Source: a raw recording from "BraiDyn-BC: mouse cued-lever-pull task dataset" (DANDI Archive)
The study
Water-restricted, head-fixed mice learn over 15 sessions to pull a lever with the right forelimb within 1 s of a tone and hold it for a water drop, while calcium activity is imaged across the dorsal cortex.

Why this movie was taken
It is one of many sessions collected to relate cortex-wide activity to movement and learning; this excerpt was not chosen for its content. Female VGluT1-Cre::Ai162 mouse, 171 days old, awake, training day 11. GCaMP6s in excitatory neurons is viewed through intact skull and reports population activity, not single cells. Olfactory bulbs are at top, visual cortex at bottom, left hemisphere on the left. Left panel: blue-excited fluorescence, fixed contrast. Right panel: blue minus violet dF/F against each pixel's 25th percentile in the clip, -4.8% (black) to +18.2% (white); some blood-flow signal remains on vessels. The clip runs 0-59.4 s, 199 frames of 9 averaged raw frames (about 0.3 s each), so faster events are blurred. Scale not recorded. Tones (0.2 s) at 3.8 and 49.0 s were followed by successful pulls, with water at 4.1 and 49.3 s. Bouts of pulling (longest 4.0-8.2 and 49.2-54.2 s) and licking were also logged, many between tones.

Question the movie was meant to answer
How does activity across the dorsal cortex vary over time and between regions, and how does it relate to tone, pulling, licking and body movement?

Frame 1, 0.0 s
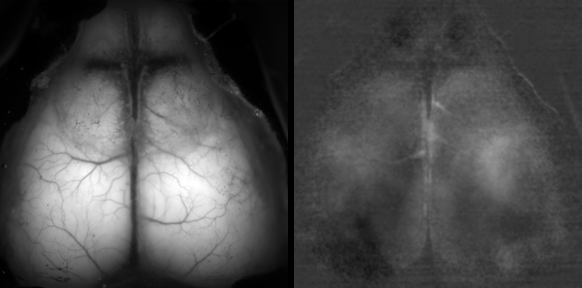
The dorsal cortex of an awake mouse is idling at moderate, uneven activity about 4 s before the tone. Its excitatory (VGluT1) neurons carry GCaMP6s, which brightens when spiking and synaptic input raise calcium. Through the skull, each point pools many cells and their processes, weighted toward superficial layers, and the indicator's decay smears activity over about a second.

Behind the olfactory bulbs lie frontal and motor areas, then somatosensory cortex laterally, retrosplenial cortex along the midline and visual cortex at the back. Thalamic input, callosal fibres and corticocortical loops link these areas, and arousal and movement shift them together. The right forelimb is controlled mainly by left motor cortex, so the task asks whether tone, pull and licking recruit that area selectively or the whole sheet.

At present the strongest activity is in right lateral cortex, probably somatosensory and perhaps its whisker region, with a weaker counterpart on the left. Frontal cortex is slightly raised on both sides, while left posterior cortex, probably visual, sits at or below its baseline. Whisking or a small postural movement could explain this pattern, as could spontaneous activity, since no tone has sounded. The bright midline sinus and its tributaries probably reflect residual blood-flow signal rather than neurons.

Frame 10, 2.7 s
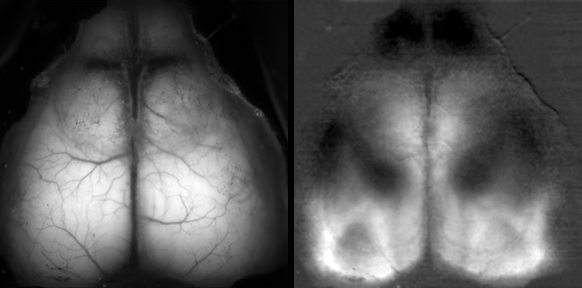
The cortex switches, before any tone, from a somatosensory-dominated state to one led by midline and posterior areas. At 0.6-0.9 s, paired patches in medial somatosensory cortex, probably limb or trunk areas, are active while visual cortex sits below baseline. They fade by 1.2 s. By 1.8 s the pattern has reversed: medial frontal (probably secondary motor and cingulate), retrosplenial and visual areas rise together while somatosensory cortex falls.

The midline activity persists, but visual cortex dips at 2.4 s and surges again by 2.7 s, most strongly in a ring that is probably higher visual areas around a less active V1, clearest on the left. Two posterior surges this fast suggest neural activity more than slow blood flow.

The near mirror symmetry suggests callosal coupling and shared thalamic or arousal drive. In other mice, similar medial and somatosensory networks alternate spontaneously. Anticipation or unseen movement could also contribute. The olfactory bulbs fall far below baseline, for unclear reasons.

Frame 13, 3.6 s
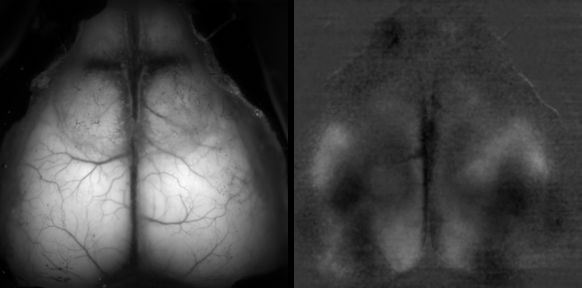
The midline and posterior activity collapses, and the cortex enters the tone period largely near baseline, with somatosensory areas leading again. The wave reaches forward first: at 3.0 s both frontal and motor areas are broadly active while visual cortex is already fading and medial somatosensory patches stay low. Everything dims by 3.3 s. By 3.6 s a crescent of anterolateral somatosensory cortex is raised on both sides, extending further medially on the right, beside depressed patches that are probably posterior whisker cortex. Only medial posterior areas, probably retrosplenial and medial visual, keep some signal.

Such a fast fall for GCaMP6s suggests firing stopped abruptly, though imperfect blood-flow correction may add to it. The crescent could reflect orofacial or limb sensation, or spontaneous alternation; a reversed signal along the skull edge hints at slight movement. The tone (3.8 s) is too late to explain the collapse. The olfactory bulbs recover towards baseline as cortex falls, which could be a motion or correction effect.

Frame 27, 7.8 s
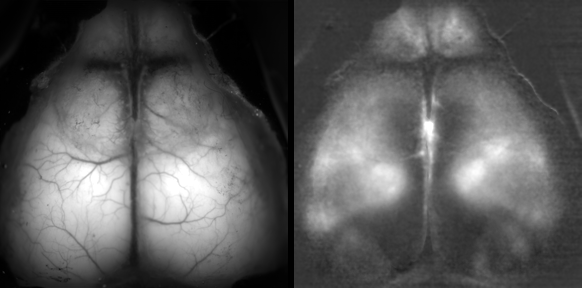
The tone, pull and water drop are followed by a sustained, two-sided somatosensory response, while retrosplenial and visual areas fall quiet. By 4.2 s activity has risen broadly, including a brief left visual patch. By 5.1 s it concentrates in a band from lateral somatosensory cortex, probably orofacial and forelimb areas, to a medial patch that is probably hindlimb or trunk. The lateral part is slightly stronger on the left at 5.1 s (16.0% against 14.7%), perhaps from the right forelimb, then weakens, while the medial patch persists to 7.8 s.

Pulling was logged throughout, licking for most of this time (4.0-6.8 and from 7.6 s), and body movement was about twice the session average, so forelimb, mouth and postural input together probably sustain the map, with callosal and motor feedback; indicator decay alone would not sustain this for over 2 s. The medial frontal strip stays low. Near-symmetry argues against recruitment of left motor cortex alone. A left posterolateral patch, perhaps auditory, appears clearly only after 6 s, too late for the tone. The olfactory bulbs rise, perhaps with sniffing, but the sinus flickers, so blood flow or motion may contribute, especially at 4.2 and 7.8 s.

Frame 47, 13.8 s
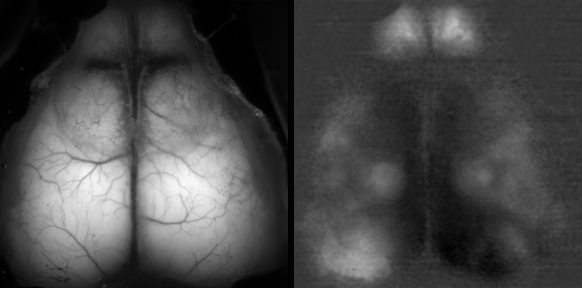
The somatosensory response wanes unevenly, and visual cortex becomes active, ending lopsided. The long pull ended at 8.2 s, and the lateral band weakens by 9.9 s. The medial, probably hindlimb or trunk, patches recover at 10.8 and 12.9 s between dips and are still faintly raised at 13.8 s. Each recovery accompanies another short pull with licking (10.2-11.0 and 12.3-12.7 s), so renewed forelimb, mouth and postural input probably drives it rather than a lingering response to the tone trial; the broad dips between could also reflect arousal or imperfect blood-flow correction.

Visual areas rise on both sides by 10.8 s, more on the left at 11.7 s. By 13.8 s the left stays active while the right falls below baseline. Because each hemisphere mainly sees the opposite field, right-sided visual input or an eye movement could explain this, as could uneven spontaneous activity; purely global arousal fits poorly.

Retrosplenial and medial frontal areas stay low, and the olfactory bulbs stay raised, perhaps from continued sniffing. The sinus flare vanished by 8.7 s while the medial patches persisted, which supports a neural origin for them; it returned briefly with the pull at 10.2 s, so the flare itself follows movement.

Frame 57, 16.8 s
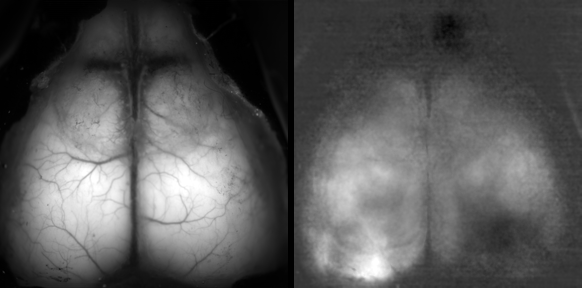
The cortex passes through two brief symmetric states, then enters broad but lopsided activation around an uncued pull. At 14.4 s visual, retrosplenial and medial frontal areas rise on both sides as lateral somatosensory cortex falls, much like the alternation before the first tone. By 15.3 s this reverses: visual cortex is quiet and the paired medial somatosensory patches return, the left one extending toward the probable forelimb area.

From 15.9 s the left hemisphere activates from frontal to visual cortex, while right posterolateral cortex drops well below baseline. By 16.8 s right somatosensory cortex has joined and the deficit has shrunk, but left visual cortex stays strongest.

The pull comes only at 16.7 s, about a second after the left forelimb area took the lead (5.2% at 15.6 s, against none on the right), and body movement was far below average until 16 s. Preparation of the right forelimb could therefore contribute, besides arousal or one-sided sensory input. The deficit probably includes posterior whisker or parietal cortex, so the visual input I suggested earlier cannot be the whole explanation; local inhibition or uneven blood-flow correction may contribute. The olfactory bulbs fall as cortex rises, the right furthest, repeating their earlier opposition and weakening sniffing as the sole cause.

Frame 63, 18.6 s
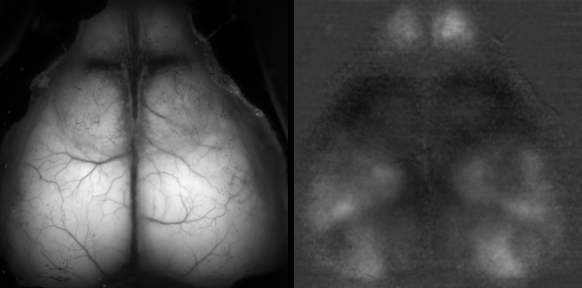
The cortex resolves its lopsided activation into a symmetric somatosensory event just after an uncued pull, and this then breaks up. From 17.1 s left visual cortex fades and the right posterolateral deficit fills in, while both somatosensory cortices brighten. By 17.4-17.7 s, under a second after the brief pull at 16.7 s, they form sharp-edged triangles matching the expected body map, from probable face and whisker areas laterally to limb and trunk medially. Such borders suggest shared thalamic drive to primary somatosensory cortex. The pull and above-average body movement make limb and postural input likely; whisking may explain the lateral map, and callosal coupling probably assists. No lick contact was logged, so licking is not needed.

From 18.0 s the triangles dim. By 18.6 s only medial patches and posterolateral remnants stand out, so input probably ends unevenly across the map. Paired visual patches strengthen as frontal, motor and midline areas sink, frontal cortex below baseline; suppressed firing or delayed blood-flow error could explain that dip.

The olfactory bulbs surge with somatosensory cortex, so their opposition to cortex is not a fixed rule. In rodents sniffing and whisking are often coupled, making a shared facial movement plausible, though unseen here.

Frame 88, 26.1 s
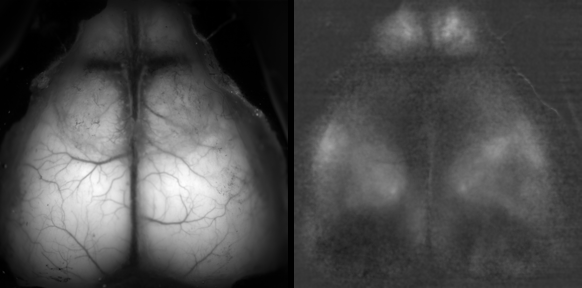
The cortex cycles through the midline-visual network, the body map and a deep trough, then rebounds from the midline outward, all without a tone. At 19.2-19.5 s retrosplenial, medial frontal and visual areas rise together as lateral somatosensory cortex sinks. By 21.0 s both body-map triangles are back, after pulls at 19.4-20.6 s. By 22.2 s lateral and posterior cortex lies far below baseline on both sides, while midline and frontal areas are largely spared. Such symmetry suggests a shared loss of excitatory drive, with no pull logged; the uncorrected fluorescence falls about as far, so blood-flow correction does not create the trough.

Retrosplenial and medial frontal areas recover first, joined by visual cortex, and reach 8-10% at 23.1 s while somatosensory cortex is still low. A pull starts at 23.2 s and licking at 23.4 s, and by 23.7 s frontal to visual cortex is raised. The sinus flare and shifting skull edge make some of that uniform rise suspect, but medial somatosensory and posterior visual patches stand above it. By 24.9 s activity again outlines limb, trunk and whisker maps, probably from body and mouth input. The map nearly fades at 25.5 s and revives with a pull from 25.8 s, while visual cortex dips. The olfactory bulbs are bright with the triangles but dark at 23.1 s, fitting sniffing-whisking coupling without proving it.

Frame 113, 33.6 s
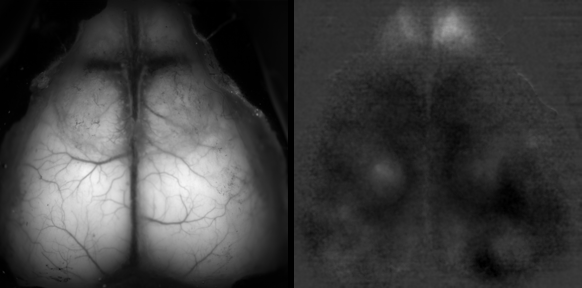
The cortex shifts from the somatosensory map to a midline state, then produces a strong, left-biased visual surge, without a tone. By 27.3 s the triangles have broken into uneven posterior patches. Retrosplenial cortex then strengthens around a weak V1, and by 30.0 s a strip reaches medial frontal cortex while somatosensory areas sink below baseline, repeating the earlier alternation. Frontal areas peak at 30.6 s, then give way to weak, diffuse activity around a brief pull at 31.1 s.

At 32.4 s visual cortex surges, averaging 14% on the left, partly beyond the display range, but only 8% on the right, and it stops sharply at somatosensory cortex. That border favours thalamic visual drive amplified locally, perhaps after an eye movement or a change of light; in other mice saccades excite V1 through retinal and pulvinar input [PMC9534749]. The brain shifts slightly at that moment, but far too little to make a signal this large, and body movement was below average.

V1 fades to baseline over the next 1.2 s, a pace GCaMP6s decay can explain once firing falls. Faint somatosensory bands follow a pull at 32.8 s, and by 33.6 s a small left patch remains, probably limb cortex, which right-forelimb input could explain. The olfactory bulbs, dim through the midline state, rise again although the triangles are absent, weakening that pairing.

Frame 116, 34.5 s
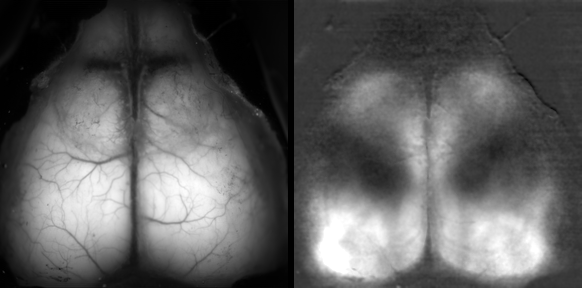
The cortex leaves its trough through the midline and posterior network, and a second visual surge follows the first by about two seconds, with no tone. At 33.9 s, as the left limb patch fades, faint paired patches appear in visual and anterolateral frontal cortex, probably motor. By 34.2 s retrosplenial and medial frontal areas have joined, and the outer, probably higher visual areas lead a weaker V1. By 34.5 s both visual cortices blaze almost equally, averaging 15.7% on the left and 14.9% on the right, while medial somatosensory cortex stays slightly below baseline.

This order and the coactive frontal and midline areas make a change of light alone, which I suggested for the first surge, less likely. Arousal or an eye movement, spread by corticocortical and thalamic loops, fits better. The brain shifts slightly at 34.5 s, as it did with the first surge, yet body movement is among the lowest of the recording and no pull is logged, so a small head, eye or breathing movement is likelier than a limb movement. The shift is far too small to create the surge and would not spare somatosensory cortex so symmetrically. That silence could reflect inhibition or absent body input. The olfactory bulbs fall again as the network rises.

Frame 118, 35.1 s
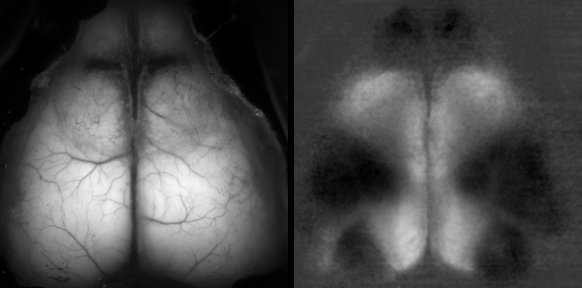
The visual surge ends within 0.6 s, while the midline and frontal network outlasts it, so these were at least two separable processes. At 34.8 s V1 dims ahead of its probable higher-visual rim. By 35.1 s V1 lies below baseline on both sides, with only a faint lateral remnant on the left, yet retrosplenial, perhaps medial visual, cingulate and anterolateral frontal (probably secondary motor) areas stay raised. Reciprocal connections among these areas probably sustain their activity after visual drive ends, much as midline networks do in other resting mice.

Somatosensory cortex sinks further below baseline, its lateral fields joining the medial ones. Body movement is well below average, so absent limb and facial input, or inhibition, could explain this. The olfactory bulbs darken in parallel, perhaps with reduced sniffing.

The visual fall appears as strongly in the uncorrected fluorescence (about 15% to -2% in left V1), while the blood-flow reference barely changes and the brain shift is far too small to matter, so firing probably stopped abruptly. Roughly half of the signal above its later trough goes in the first 0.3 s; GCaMP6s in other transgenic mice loses half in 0.36-0.51 s on average, with wide variation [PMC4177405], so the fall is fast but plausible for this indicator.

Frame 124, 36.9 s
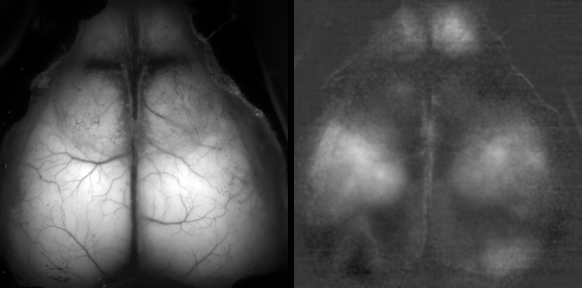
The cortex hands over from the midline and frontal network to the somatosensory body map as an uncued pull begins, starting at the map's outer edge. At 35.4 s frontal activity broadens into probable motor cortex as faint lateral somatosensory patches appear, probably orofacial or whisker areas. These strengthen by 35.7 s as the medial deficits fill and the midline fades. By 36.3 s activity has spread inward toward limb and trunk areas, and by 36.9 s both triangles are bright, the left more so.

The pull was logged at 35.6-36.5 s without lick contacts, so forelimb and postural input probably drive the map, with facial movement perhaps leading it. Frontal activity was already high before the pull, so motor cortex could help to prepare it. In another lever-pull study, cortical activity predicted self-initiated pulls seconds ahead [PMC9671502]. The sinus flare at 36.6 s is probably vascular or motion-related, but the triangles precede and outlast it, supporting a neural origin.

A right visual patch grows from 36.3 s while part of left visual cortex stays low, perhaps reflecting left-field input or an eye movement. The olfactory bulbs brighten by 36.0 s as the map emerges, making sniffing-whisking coupling plausible again.

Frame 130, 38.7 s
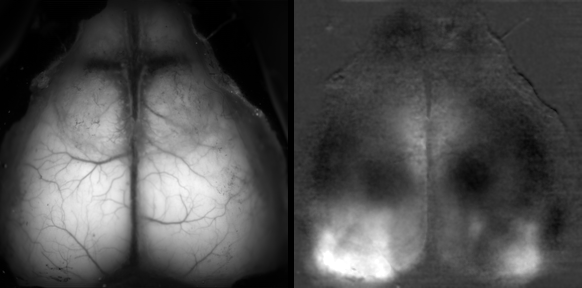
The cortex swaps its somatosensory map for the midline and visual network, passing through a lopsided trough with no tone nearby. The body-map triangles peak at 37.2 s, then fade over about a second as midline and posterior areas sink below baseline. The pull ended at 36.5 s, so withdrawn body input probably starts the decline. The trough is deepest in right posterior cortex at 38.1 s, so a global lull cannot fully explain it; local inhibition may add to it.

By 38.4 s medial frontal, probably cingulate and retrosplenial areas have risen, with left higher visual areas around a weak V1. By 38.7 s the left V1 region has filled in and its surroundings reach the display limit, averaging 15% against 5% on the right, which keeps mainly a lateral patch. This repeats the 34.2-34.5 s order, supporting recurrent network recruitment, perhaps by arousal or an eye movement. The left dominates at 32.4 and 38.7 s but was nearly matched at 34.5 s, so the bias varies, as shifting gaze or visual input would make it.

Medial somatosensory patches sit below baseline, and the olfactory bulbs fade, left first. The brain shifts slightly at 38.7 s, as at the earlier surges, although body movement is low; the shift is too small to explain the signal.

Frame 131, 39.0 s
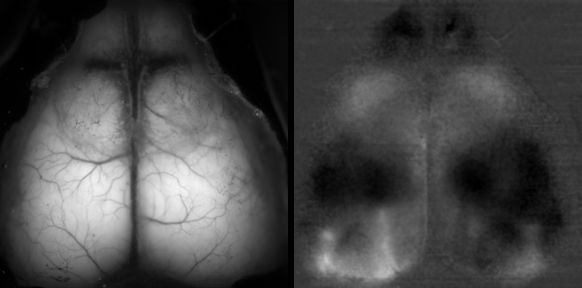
The visual surge drops sharply, V1 falling further than its surroundings, while activity shifts forward into frontal cortex. Within 0.3 s left V1 falls from about 14% to 4% and right V1 from 6% to baseline. Strips along the medial and lateral edges of left visual cortex, probably higher visual areas, stay active, with a weaker lateral remnant on the right. Recurrent input may sustain these areas after thalamic drive to V1 weakens. The drop is equally large in the uncorrected fluorescence while the blood-flow reference is steady, so it probably reflects a sudden loss of firing rather than a correction or motion error.

Paired anterolateral frontal patches, probably secondary motor cortex, rise as the medial frontal area beside the midline weakens. Frontal cortex is therefore newly recruited here, not merely outlasting the visual surge, and its medial and lateral parts can separate. Visual-to-frontal projections or preparation for movement could explain this.

Medial and lateral somatosensory deficits deepen and merge on both sides, as at 35.1 s, perhaps through lost body input or inhibition; body movement is low. Both olfactory bulbs darken in parallel, and the slight brain shift largely disappears.

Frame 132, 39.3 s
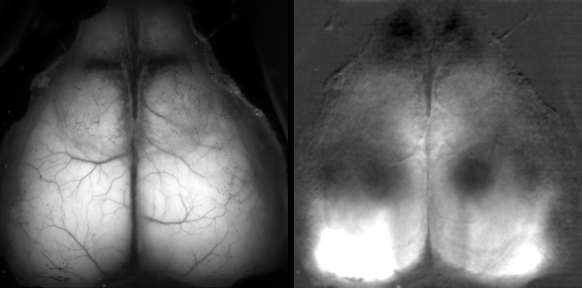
The visual cortex surges again within 0.3 s, as an uncued pull begins, so the drop at 39.0 s was a brief interruption. Left visual cortex refills past the display limit, V1 included, while the right averages 15% and saturates only laterally, keeping the left bias. Retrosplenial and posterior medial frontal (probably cingulate and secondary motor) areas rise too, and the anterolateral frontal patches lose their outline in broader, moderate frontal activity. Renewed thalamic drive spread by corticocortical loops, perhaps with arousal or an eye movement, could produce this. The pull, logged from 39.3 s, could contribute, although other pulls bring no such surge.

The whole swing, about 15% to 4% to 20% in left V1, is present in the uncorrected fluorescence while the blood-flow reference changes by about 1%. The brain shifts slightly with the surge, but could alter V1 by only about half a percent. Drive to visual cortex therefore probably stopped and restarted within a second.

Somatosensory cortex shares some of the rise but keeps paired medial dips, probably limb or trunk areas, deepest on the right. That selectivity further favours a neural source. The olfactory bulbs stay low.

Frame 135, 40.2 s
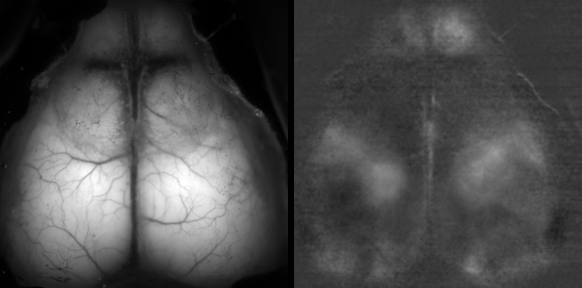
The cortex hands over again from the visual and midline network to the somatosensory map during an uncued pull, this time recruiting only part of it. By 39.6 s the visual surge and midline activity have dimmed together, with the posterolateral rim of left visual cortex lasting longest, and the medial somatosensory deficits are filling. V1 takes about 0.9 s to return near baseline, so fading drive plus GCaMP6s decay explains it; the uncorrected fluorescence falls faster as the blood-flow reference also drops, probably because blood volume rises after the surge.

By 40.2 s a band runs on each side from lateral, probably orofacial and forelimb, cortex to a medial patch that is probably hindlimb or trunk, with the right broader. Left posterior whisker cortex stays below baseline, and frontal and midline areas are quiet. This resembles the pattern after the first pull. The pull at 39.3-39.9 s, with no lick contacts, makes forelimb and postural input likelier than whisking or licking.

The olfactory bulbs recover, right first, with little whisker-area activity, weakening the sniffing-whisking explanation. The sinus flare at 39.9 s is probably vascular or motion-related; the somatosensory patches strengthen as it fades.

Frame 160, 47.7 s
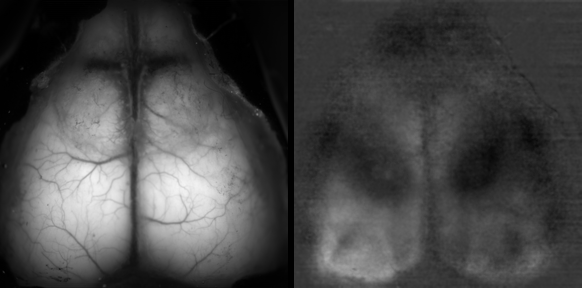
The cortex runs through another cycle of somatosensory and midline-visual states, including a cortex-wide activation and a strong visual surge, still with no tone. At 41.4 s, after a brief pull, the paired limb and trunk bands persist while visual cortex falls far below baseline, the left lowest; delayed blood flow after the previous surge may deepen this. By 42.6 s most cortex is depressed except a right visual patch, which spreads until right visual cortex averages 10% at 43.2 s and the left only 1%. Visual drive can therefore favour either side, perhaps with gaze or left-field input. Medial frontal and retrosplenial areas join by 43.8 s, while left V1 stays low within an active rim.

At 45.3 s nearly the whole sheet is raised, just after a short pull (44.9-45.1 s), although the midline and frontal rise came first; little brain shift argues against motion error. By 46.5 s activity has narrowed to the body maps, strongest in left posterior whisker cortex, suggesting facial input. At 47.4 s visual cortex surges abruptly, averaging 14% on the left and 8% on the right, while somatosensory and lateral frontal cortex sit at or below baseline. By 47.7 s the surge has more than halved, leaving left-biased visual and midline activity just over a second before the tone.

The olfactory bulbs brighten with the maps and darken with the midline state, again fitting sniffing-whisking coupling or a shared artefact.

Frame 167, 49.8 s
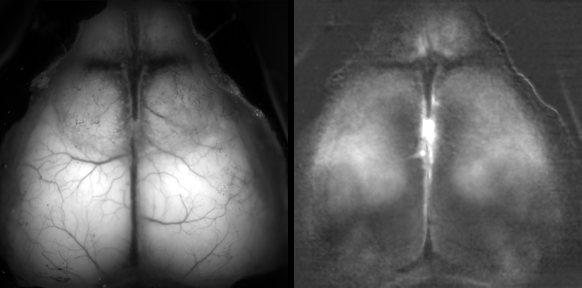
The second trial pulls the cortex out of a midline state into somatosensory and motor activity, and this time the left hemisphere leads. Before the tone, visual cortex falls far below baseline by 48.3 s, while retrosplenial and medial frontal areas persist; a right medial visual patch revives at 48.6 s. The first tone instead met a somatosensory-leaning cortex, so the mouse can respond from different starting states.

At 49.2 s, as the pull begins, a band appears in somatosensory cortex, probably forelimb to trunk, stronger on the left (4.4% against 2.5% in the forelimb area). Right-forelimb movement and its sensory feedback could explain this, but the first trial and most uncued pulls began without such a lead, only those at 10.2 and 32.8 s resembling it, so one trial is weak evidence. By 49.5 s frontal motor and somatosensory areas rise on both sides, and by 49.8 s both limb maps stand out, the left stronger. Licking, logged from 49.2 s, bracing and callosal spread could recruit the right.

No distinct auditory response appears. The skull-edge shift and sinus flare make the uniform part of the rise suspect, but not the left-first pattern. The olfactory bulbs brighten with the maps again.

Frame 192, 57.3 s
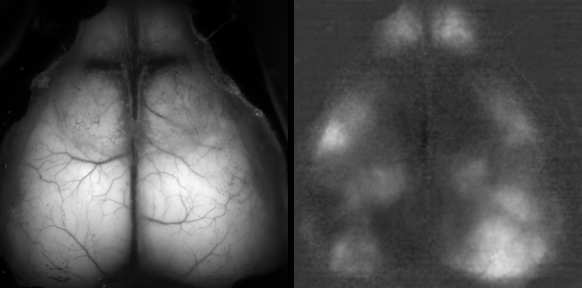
The second pull settles into the same sustained somatosensory state as the first, and this breaks apart only after later pulling and licking end. From 51.0 to 53.4 s both body maps stay bright while retrosplenial and medial frontal areas stay quiet. The left lead is brief: by 53.4 s the right medial patch, probably hindlimb or trunk, is the brightest, so bracing and whole-body movement probably outweigh the right forelimb; body movement is well above average. The sinus flare fades while the maps strengthen, supporting their neural origin.

The pull ends at 54.2 s, yet the maps remain bright at 56.1 s, too little decline for GCaMP6s decay alone. Body movement stays high, and another short pull with licking was logged at 55.4-55.6 s, so body and mouth input probably continues. Right visual cortex rises by then. By 57.3 s, as movement falls below average, the maps have collapsed to faint medial patches and paired anterolateral, probably orofacial, patches, strongest on the left, perhaps from mouth movement without lick contact.

Visual cortex again turns lopsided after a long pull, but now favours the right; midline areas are quiet as they were after the first pull, so one-sided visual activity does not need the midline network. The olfactory bulbs peak near 55 s and fade with the maps.

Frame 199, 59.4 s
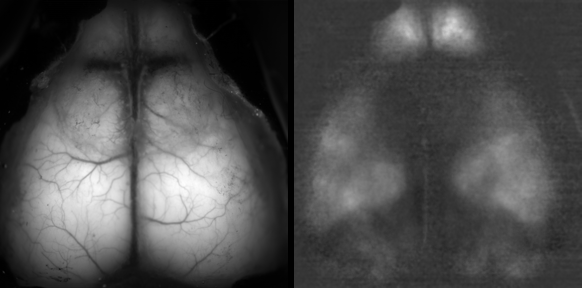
The cortex rebuilds its somatosensory map around another uncued pull, replacing the right-sided visual activity. From 57.6 s the left map spreads from its orofacial patch while right visual cortex stays strong. By 58.2 s that visual patch is fading and right somatosensory activity builds around a posterior patch, probably whisker cortex. The pull follows at 58.3-58.6 s, with a lick contact at its end, and by 58.8 s both triangles are bright and nearly symmetric, with weaker visual activity on both sides. The map therefore starts before the lever moves, perhaps from facial movement or preparation, and limb and postural input with callosal coupling probably unites the two sides.

By 59.4 s visual cortex is near baseline and the triangles are dimming slowly enough for GCaMP6s decay. A weaker core in the right triangle may separate limb from whisker areas. Midline cortex rises only weakly.

Because a new pull accompanies it, this return is probably a fresh event rather than a continued response to the long rewarded pull. The olfactory bulbs dim as the maps build and brighten only by 59.1 s, so sniffing-whisking coupling is loose at best.

